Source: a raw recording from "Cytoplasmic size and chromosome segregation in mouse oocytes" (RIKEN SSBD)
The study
The authors artificially halve or double the cytoplasm of mouse oocytes, film controls alongside, and ask whether cytoplasmic volume affects the acentrosomal spindle and the chromosomes in meiosis I.

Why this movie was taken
It is one of many live confocal recordings collected to compare oocytes of different cytoplasmic size. Whether this oocyte is halved, doubled or control was not recorded, nor was the stage at the first frame. Left panel: fluorescence, maximum projection of 11 planes 4 µm apart; green (EGFP channel) is probably spindle microtubules and magenta (mCherry channel) probably chromosomes, both inferred because the archive names no markers. Right panel: transmitted light, middle plane only. Field 53 µm, 0.119 µm per pixel; 200 frames about 5.02 min apart, 0 to 1000 min. Depth is lost in the projection. Jumps of the whole field are probably the microscope re-centring on the chromosomes. Images are smoothed, gamma 0.8, with one fixed contrast per channel, so a weak channel may show mostly background; bleaching is uncorrected. Thirteen frames are missing and black. The recording was not selected for its content and may be uneventful.

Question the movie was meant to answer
How do the spindle and chromosomes behave over time in an oocyte in meiosis I, and does this depend on cytoplasmic size?

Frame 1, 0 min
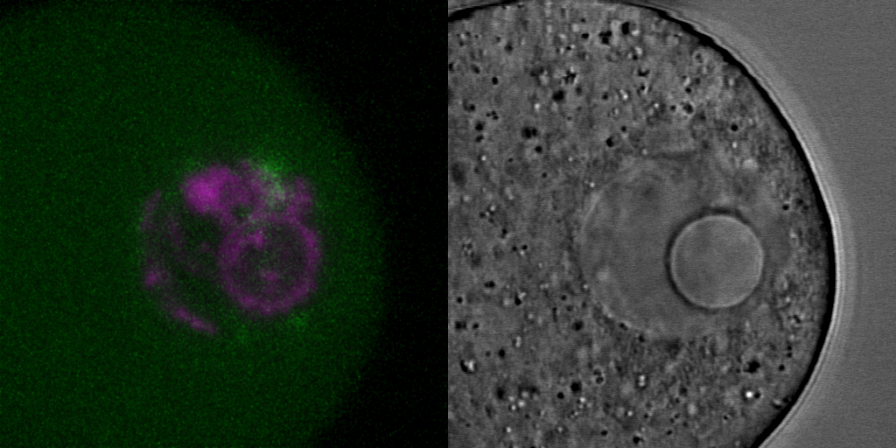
This is a fully grown mouse oocyte still in prophase I arrest, or only just leaving it, with its nucleus, the germinal vesicle, not yet dismantled. The nuclear outline, roughly 24 µm across and close to the cortex, is still visible in transmitted light and encloses one nucleolus about 11 µm wide. The presumed chromosome marker rings that nucleolus and forms clumps and strands toward the nuclear periphery. Such a ring is known from other work as the "surrounded nucleolus" state, typical of transcriptionally quiet, meiotically competent oocytes.

The probable microtubule marker is diffuse in the cytoplasm and dimmer over part of the nucleus, which fits an envelope that still excludes it. A brighter patch at the nuclear edge, beside the chromatin clumps, is probably an acentriolar microtubule-organizing centre. No spindle has formed.

Normally, CDK1 activation breaks down the envelope, the nucleolus disperses, and organizing centres and chromosomes assemble microtubules into a bipolar spindle without centrosomes. Bivalents align over several hours, then the spindle reaches the cortex, homologues separate and a polar body is expelled.

The experiment asks whether cytoplasmic volume, by setting the supply or dilution of spindle components and checkpoint signals, alters this sequence. This oocyte's size class is unknown.

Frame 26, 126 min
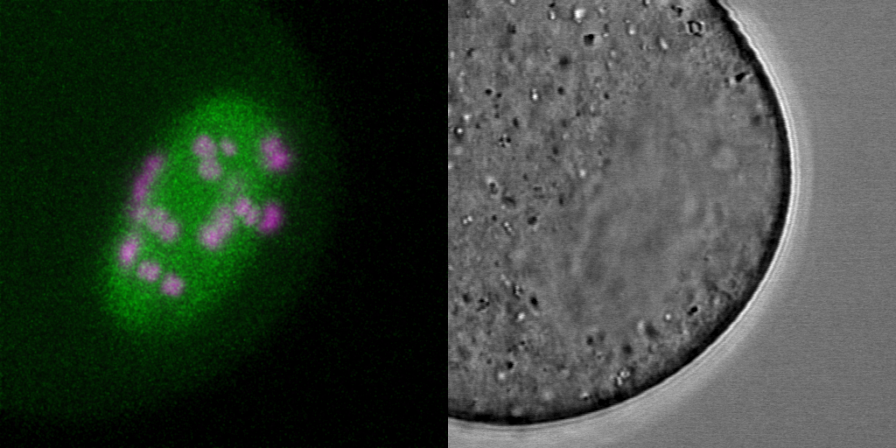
The oocyte has resumed meiosis and is in prometaphase I, building an elongated spindle before its chromosomes have aligned. By 10 min the nuclear outline and nucleolus have gone and the chromatin is collapsing into dense clumps, so the oocyte was within minutes of breakdown at the start, presumably with CDK1 already rising.

By 40 min the clumps are resolving into separate bodies, probably bivalents, around a growing microtubule mass. This supports the marker identities. Known work attributes such assembly to RanGTP near chromatin and to acentriolar organizing centres. By 60–85 min many chromosomes lie around a roughly 20 µm microtubule ball, which then lengthens to about 30 µm by 126 min, probably as motors such as kinesin-5 slide antiparallel microtubules apart.

The chromosomes remain scattered along the spindle without a metaphase plate, so stable biorientation is probably still incomplete. Granules are sparse around the spindle, suggesting that it or the former nuclear region excludes larger organelles.

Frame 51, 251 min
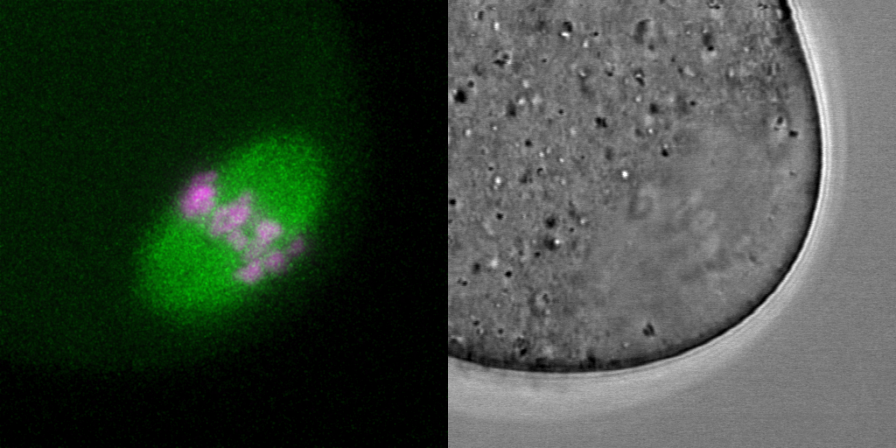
The oocyte is gathering its chromosomes at the spindle equator, moving from prometaphase toward metaphase I. At 146 min the probable bivalents are still scattered along most of the spindle, and by 191 min most have moved into a broad central band, leaving both polar regions nearly empty. Progress is uneven: a few chromosomes lag at 211 min and the band loosens slightly at 231 min, before forming an oblique plate about 15 µm long at 251 min. Spindle tilt in the projection could account for some of that loosening.

Known work attributes such congression to chromokinesins and CENP-E, followed by repeated Aurora B/C-dependent correction of kinetochore attachments. Alignment alone does not prove that every attachment is correct, and no homologues have separated, consistent with the checkpoint still restraining APC/C.

The spindle is longest at about 146 min, near 31 µm, then shortens to about 25 µm by 251 min while its width hardly changes. The plate is seen nearly edge-on at the end, so tilt is unlikely to explain all of this; growing inward tension as bivalents become bioriented, or microtubule loss at the poles, are plausible causes. The spindle axis turns but stays close to the cortex, probably reflecting the nucleus's peripheral start.

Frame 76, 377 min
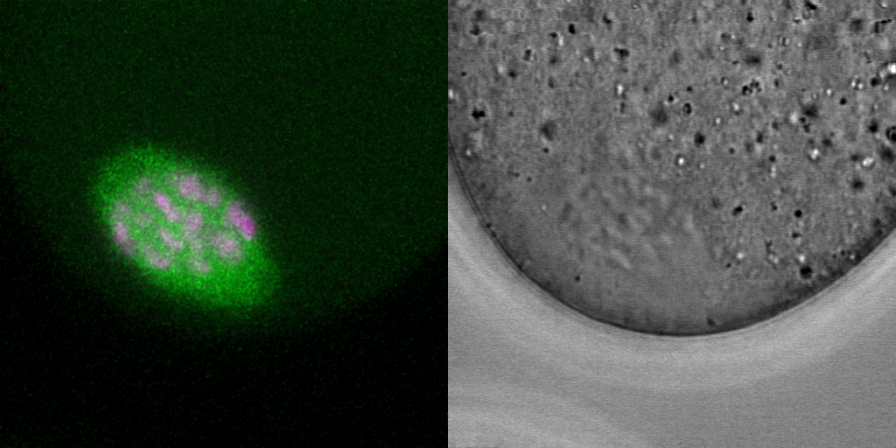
The oocyte holds in metaphase I-like alignment for most of this interval. From 251 to 352 min the probable bivalents stay in a central band across a spindle about 25 µm long, with occasional outliers at its margins. They then appear spread through the middle of the spindle from 357 to 377 min, across a patch roughly 16 µm along its axis.

The spread probably reflects a tilting spindle whose disc-like plate is now seen obliquely, as the bodies remain centred and look more separate. The projected spindle shortens by about a tenth at the same moment, as a tilt of roughly 30° would produce, although some real loosening of alignment cannot be excluded. Two separating chromosome masses are absent, arguing against anaphase.

The spindle axis turns by roughly 80° but stays broadly parallel to the nearby cortex, suggesting that much of the turn is the oocyte rolling. At about 6 h after envelope breakdown, the absence of separation is unremarkable for mouse meiosis I, when APC/C activation is typically still incomplete.

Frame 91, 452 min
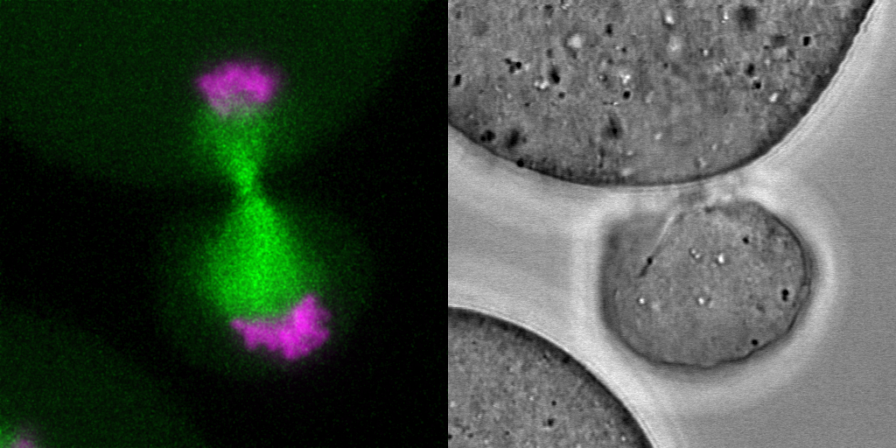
The oocyte has entered anaphase I and extruded its first polar body. Anaphase begins between 377 and 382 min: at 382 min the chromosomes have nearly doubled in number and form two obliquely viewed sets about 12 µm apart, growing to 19 µm by 387–392 min. APC/C-driven securin and cyclin B1 destruction has presumably released separase to cut arm cohesin.

The separating spindle initially lies nearly parallel to the surface, and by 387 min, within about 10 min of onset, the nearby membrane bulges and creases against its middle. Such early furrowing is typical of spindles that are not perpendicular to the cortex, because their midzone lies close to it (PMC6168559). The curved spindle then swings round, leaving one set outside and the other inside by 412 min. Its changed angle to the cortex means this is more than the oocyte rolling; actin-driven anchoring of one pole and ring contraction probably contribute.

By 452 min cytokinesis has squeezed the microtubules to a 2–3 µm waist, probably a forming midbody, with the sets about 29 µm apart. No chromosome is evident between them, but correct segregation is unproven. The polar body is about 20–25 µm wide, near 44% of the oocyte's estimated width, so it is not oversized for a mouse oocyte: controls average 40–43% (PMC7341875).

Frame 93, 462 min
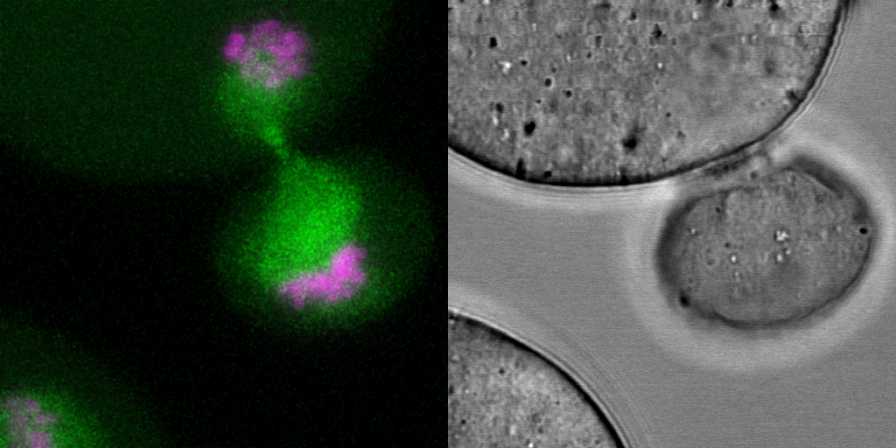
The oocyte is in telophase I, dismantling the central spindle as cytokinesis of the first polar body nears completion. The microtubule bridge dims and thins at the waist by 462 min but can still be traced, so abscission is not demonstrated. The oocyte-side microtubules have also weakened, while those in the polar body form a broad, blunter mass and its cytoplasm looks brighter. This fits interpolar microtubules depolymerising and releasing marker, although a shift in focal depth could contribute.

The oocyte's chromosomes change from a compact cap to a knobbly ring with a paler centre, while the polar body's set stays a curved plate. The ring probably reflects chromosomes arranged around a microtubule core and now tilted toward us, rather than decondensation. Mouse oocytes normally enter meiosis II without rebuilding a nucleus, as CDK1 activity recovers. The two sets remain about 28 µm apart, so the main anaphase separation appears finished. The polar body's creased surface is smoothing, probably as its cortex relaxes.

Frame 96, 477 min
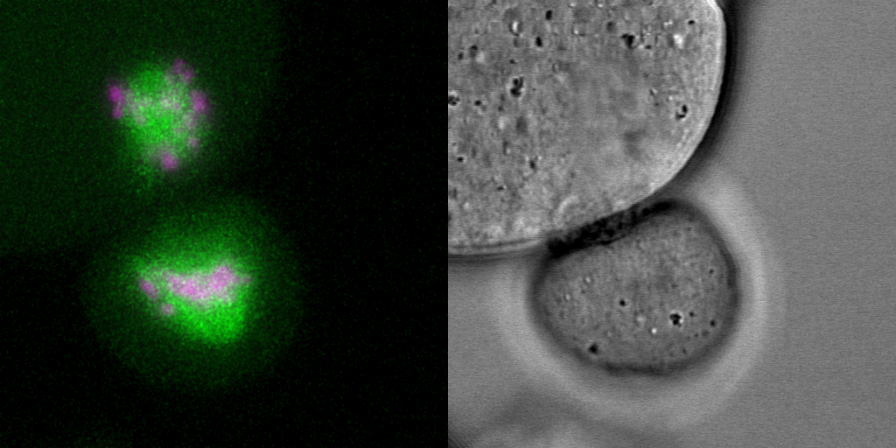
The oocyte has begun meiosis II, replacing the old anaphase spindle with new microtubules around its chromosomes. The intercellular bridge is only a faint thread at 467 min and cannot be traced from 472 min. Its microtubules have therefore largely disassembled, though a membrane connection could persist unseen.

The oocyte's chromosomes, probably dyads, spread as separate bodies around a brightening microtubule ball 11–14 µm across by 477 min, supporting the earlier idea of a microtubule core. They stay condensed with no visible nuclear envelope, consistent with the known recovery of CDK1 activity and chromatin-driven, acentrosomal assembly.

The polar body behaves similarly. Microtubules fade on its oocyte-facing side and build up on the far side of the chromosomes, turning a telophase remnant into a probable new spindle. Its plate moves toward the cell's centre and loosens at one end. The two sets now appear about 21 µm apart, down from 28 µm, perhaps because new microtubules push the plate inward, although rotation could shorten the projected distance.

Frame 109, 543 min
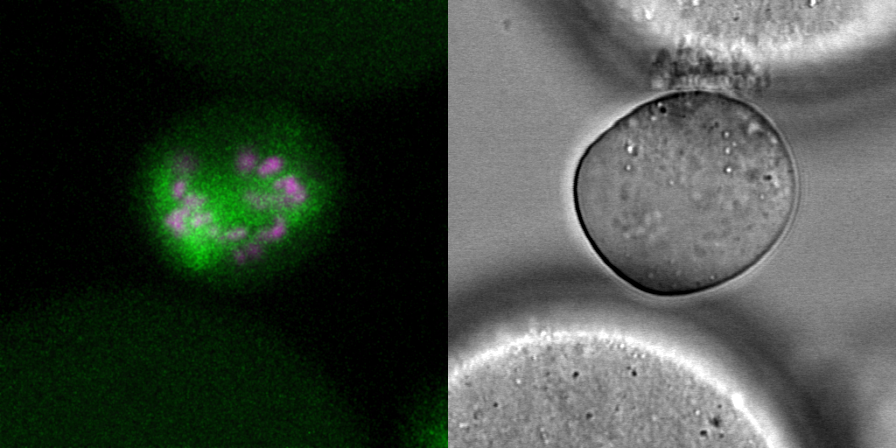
The polar body is failing to resolve a bipolar meiosis II spindle so far. By 497 min its plate has broken up and microtubules reach as an arm toward the oocyte. From 513 to 543 min separate chromosomes, some two-lobed like dyads, are scattered over about 15 µm around a broad microtubule mass. They remain condensed, so CDK1 activity has probably persisted or recovered here too. The array fills most of this roughly 25 µm cell, and confinement or a shortage of pole-organizing factors may hinder focusing, though this could simply be slow prometaphase.

The oocyte's microtubule ball is similarly ringed by chromosomes at 497 min. Microtubules then bulge beyond the chromosomes on one side, possibly the start of elongation, but the spindle is partly cropped and by 543 min out of view as the field centres on the polar body.

The two chromosome sets, about 21 µm apart at 477 min, are over 40 µm apart by 533 min. The polar body has shifted along the oocyte's surface or the oocyte has rolled; either suggests a loosened or severed bridge.

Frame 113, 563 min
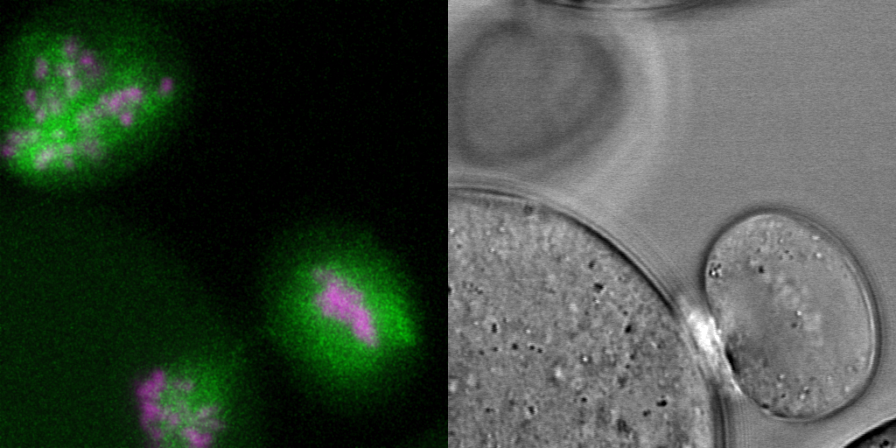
The polar body remains in a disorganised meiosis II-like state, and its chromosomes are spreading rather than aligning. Its microtubules change from a broad mass at 543 min into a fan by 553–558 min, strongest at one corner, with a chromosome-bearing arm toward the opposite cortex. By 563 min the chromosomes span about 20 µm, with one beyond the arm's main cluster. The cell forms a corner near the arm's tip at 553–558 min; microtubules may be pushing the cortex, though contraction could also shape it. This supports failed bipolar focusing over merely slow assembly, without proving it.

The field shifts, and by 563 min another small cell, probably a polar body, is in view against a second oocyte. It holds a compact plate about 11 µm long with microtubules on both sides, so small volume alone need not prevent alignment. This second oocyte contains chromosomes around a microtubule mass near its cortex. It lies on the opposite side of the polar body from the parent oocyte, so it is not the source of the distant chromosome set followed to 533 min; that set belongs to the parent, and the widening separation still suggests a loosened or severed bridge.

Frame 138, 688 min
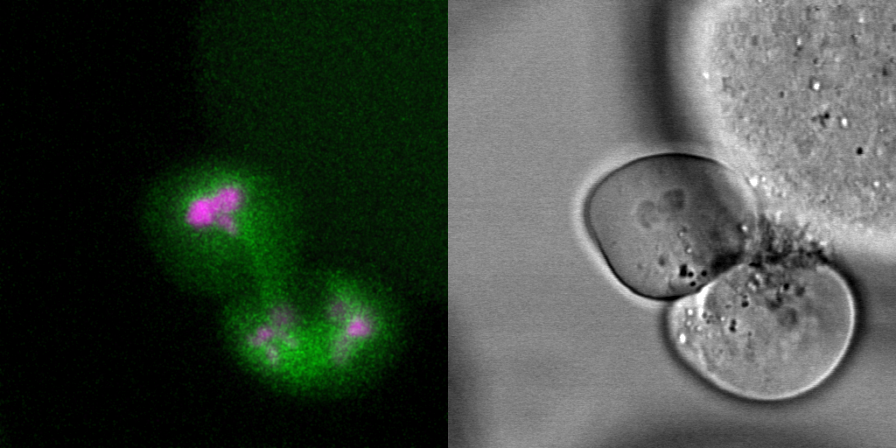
The wayward polar body has divided into two, an apparent escape from meiosis II arrest without tidy alignment. By 593–603 min it has lengthened, with chromosomes scattered from end to end. An indentation appears by 608 min, a furrow is clear at 623 min, and it is two-lobed by 648 min, while one chromosome group gathers at its far cortex. The pair can be followed as the field moves, and at 658–668 min stragglers are stretched along the bridge between the halves.

At 688 min one daughter holds a compact cluster with a smaller piece attached, probably a straggler that caught up. The other holds two clusters with microtubules between them. This three-way split suggests a multipolar spindle, correcting my picture of a simply stalled one. Separase activation after loss of Emi2-dependent arrest is plausible, though sister separation is unproven. Smooth rounded bodies lie within the first cluster's outline; they could be re-forming, fragmented nuclei or simply condensed chromatin.

The neighbouring oocyte, by contrast, turns its chromosome-ringed microtubule ball, about 11–13 µm across until 628 min, into a spindle 16–17 µm long by 633–638 min, with microtubules extending on both sides of a broad chromosome band. Bipolar meiosis II assembly therefore proceeds there while the polar body divides.

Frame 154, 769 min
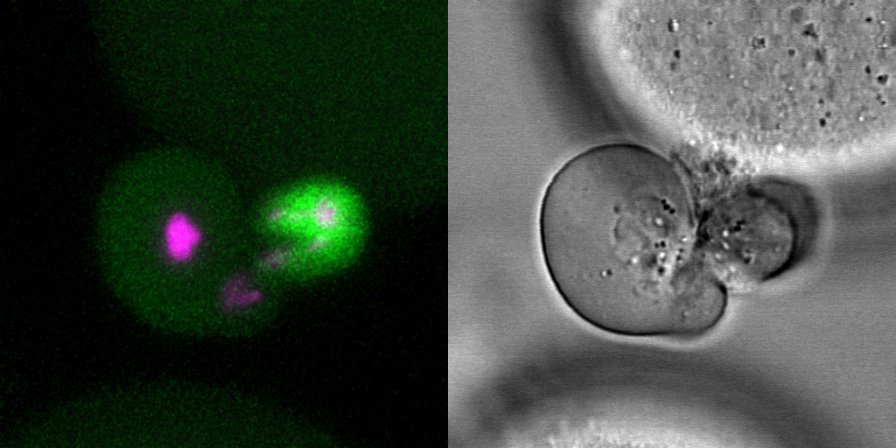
The divided polar body is still remodelling, and its larger daughter appears to be taking back part of its sister. Through 714 min a faint microtubule bridge joins the pair; by 729 min it is gone, and the larger daughter's microtubule signal has faded to a diffuse background. Its chromosomes have drawn into one dense mass about 4–6 µm long, without clear anaphase, fitting telophase-like compaction or a small, abnormal nucleus.

The smaller daughter instead keeps a strong microtubule array, bent into an arc with chromosomes strung along it. From 744 min it constricts between two lobes. By 769 min one lobe has dimmed to the larger daughter's level and shares its outline, suggesting fusion or flow through an unsevered channel, though overlap remains possible. The larger daughter has grown and the smaller shrunk to about 12 µm, its microtubule marker brightening, perhaps by concentration.

My report of completed division into two was therefore premature: cytokinesis was probably incomplete, and chromatin still lies near the neck.

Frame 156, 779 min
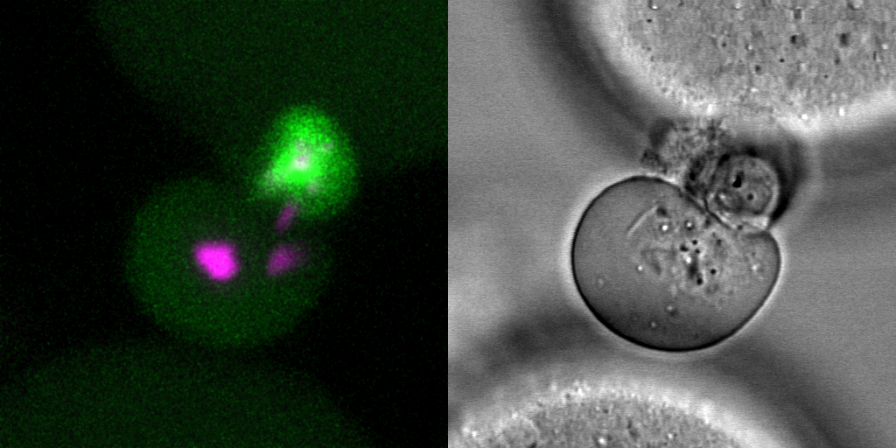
The larger daughter now appears to have absorbed the smaller one's lobe. Its remaining shoulder flattens by 774 min, and by 779 min one smooth contour, about 24 µm across, is interrupted only by the cleft beside its sister. This strengthens fusion or channel flow over simple overlap, with cortical tension probably rounding the combined cell.

The lobe's fainter chromatin compacts from a V-shaped patch and ends up about 8 µm from the dense main mass, without detectable microtubules around it. It has probably come under the larger daughter's cytoplasmic state, giving that cell two chromatin bodies. A third, rod-like piece emerges from the smaller daughter's microtubule array and lies near the cleft, perhaps carried through a channel or left behind as microtubules withdrew.

The smaller daughter swings around its sister while its arc of microtubules gathers into a broad focus around the remaining chromosomes. Its marker stays much brighter throughout the cell, arguing against free cytoplasmic exchange now, so the neck may be narrow or sealed.

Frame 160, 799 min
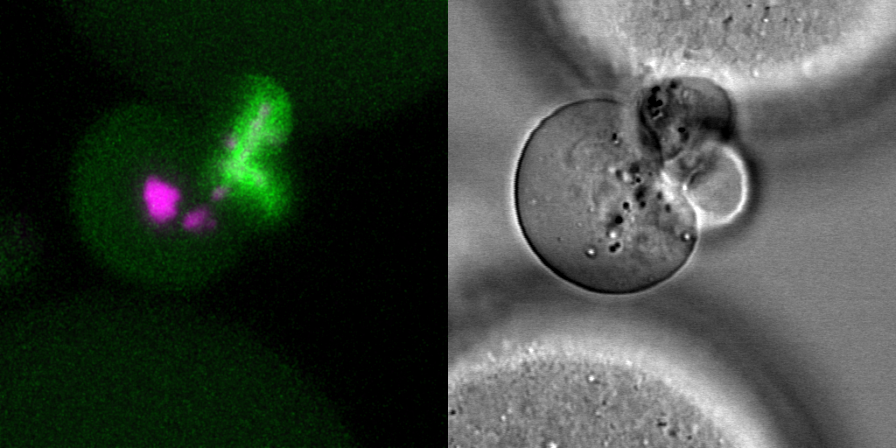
The smaller daughter is now two-lobed, with its microtubules bent into an L rather than organised as a bipolar spindle. From 789 min a side lobe emerges, and by 799 min it is a rounded, largely granule-free compartment about 7 µm wide beside a darker, granular one. Chromosomes lie in a file along the granular arm, while the side lobe holds strong microtubule-marker signal but little evident chromatin. This could be a bleb forced out by cortical contraction, or another misplaced cytokinetic attempt. A rounded profile was already visible there at 779 min, however, so rotation may be exposing an existing lobe, and the "broad focus" I described was probably partly an end-on view of the bent array.

The larger daughter stays rounded, with dim marker, so the cytoplasms still appear unmixed. Its two chromatin bodies draw from about 8 to 5 µm apart, by movement or rotation, while the rod-like piece at the neck shortens to a spot. That piece remains at the boundary, so its transfer is unproven.

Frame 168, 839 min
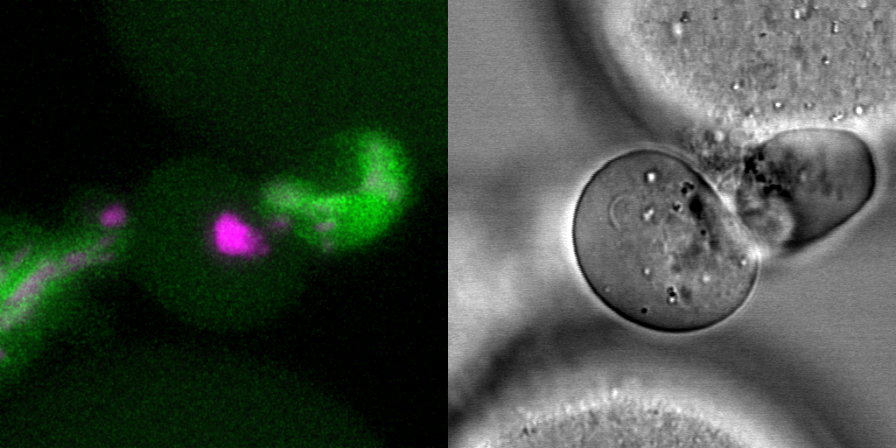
The smaller daughter keeps a bent microtubule array and probably keeps its side lobe too, with no bipolar spindle recovered. At 819 min one rounded profile, about 15 µm across, has replaced the two lobes, but at 834–839 min a small rounded body again lies beside the cleft and contains the near end of the array, with chromosomes in it. The lobe was therefore more likely turned out of view than stably resorbed, which weakens the idea of a brief bleb and leaves a misplaced, incomplete furrow plausible. The microtubules change from an L into a broad C following the cortex, while the cell elongates away from its sister. They probably bend against the cortex, or their growth helps deform it. Condensed chromosomes stay scattered along the array.

In the larger daughter, the two chromatin bodies overlap by 834 min, probably coalescing, though rotation could stack them. The spot at the neck persists, and the marker stays dim, so the cytoplasms still seem separate.

Another cell drifts into view with chromosomes strung along a microtubule array at least 20 µm long and one beyond its tip. Such disorganisation may therefore not be unique to this polar body.

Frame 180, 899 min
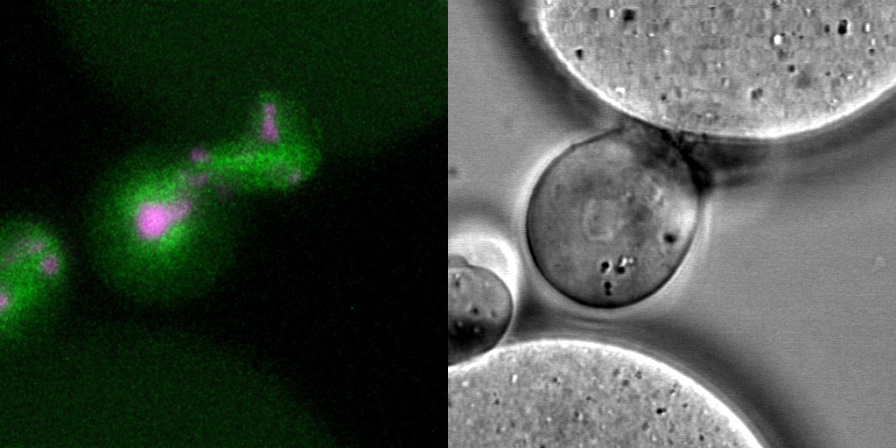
The larger daughter has apparently reopened to its sister, and the sister's microtubule array now extends to its chromatin. At 849 min the larger daughter's marker is still dim, while one end of the smaller daughter's array, lying by the small rounded lobe in the cleft, reaches the neck; by 859 min that end is a bright focus beside the larger daughter's chromatin. At 874 min a bulge about 10 µm wide stands on the larger daughter by this focus, and it is smoothed away by 889 min, consistent with absorption of another lobe together with its microtubules.

By 879–889 min microtubules surround the chromatin, where the signal more than doubles. The rest of the cytoplasm brightens only by about a tenth, while the smaller daughter dims by about a third through 899 min. The change is therefore mainly a shift of the array and local assembly rather than marker mixing freely through the whole cell, but it still needs an open channel or fusion, so the separation I inferred through 839 min was probably temporary. Active CDK1 or other M-phase factors may have crossed too, helping the chromatin hold microtubules again.

Chromosomes now form a broken chain through the neck and the main mass grows a tail toward it, suggesting that chromatin is being pulled along the shared array, though its direction of transfer is unclear. One rod stays at the smaller daughter's far end; no bipolar plate has formed.

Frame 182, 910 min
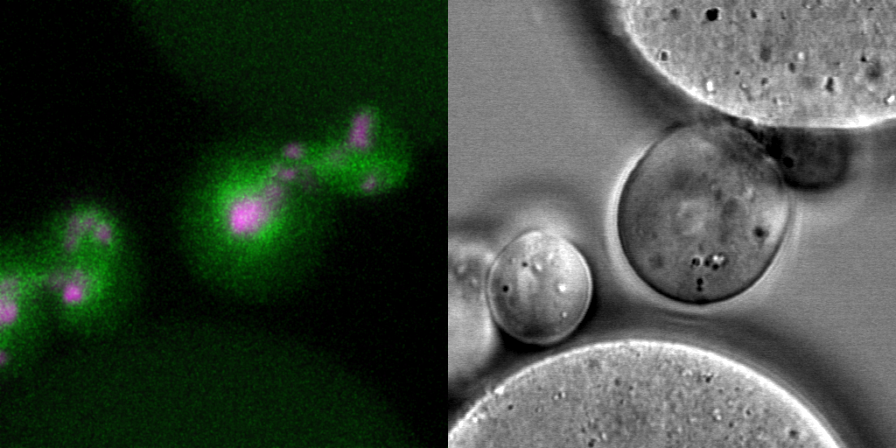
The divided polar body changes little while its two parts stay linked by the array. The smaller daughter's array dims further near the neck, while microtubules stay equally strong around the larger daughter's chromatin. This fits the open connection I proposed but adds no new sign of marker moving into the larger part. The chromosome chain holds almost the same spacing from the main mass, so active transport toward that mass is not evident over these 10 min. The strained or snagged chromosomes probably remain tethered in the neck, and no bipolar plate has formed.

The neighbouring small cell is more active at its surface: a pointed bulge at 905 min gives way to a smooth, round profile about 12 µm across by 910 min. Cortical contraction followed by relaxation could do this, though rotation is also possible. Now more fully in view, it holds two separated chromatin groups, with microtubule signal and faint chromatin reaching toward an adjoining cell or lobe. This looks like another incomplete, disordered polar-body division, strengthening the earlier hint that such behaviour is not unique, but its division was not witnessed.

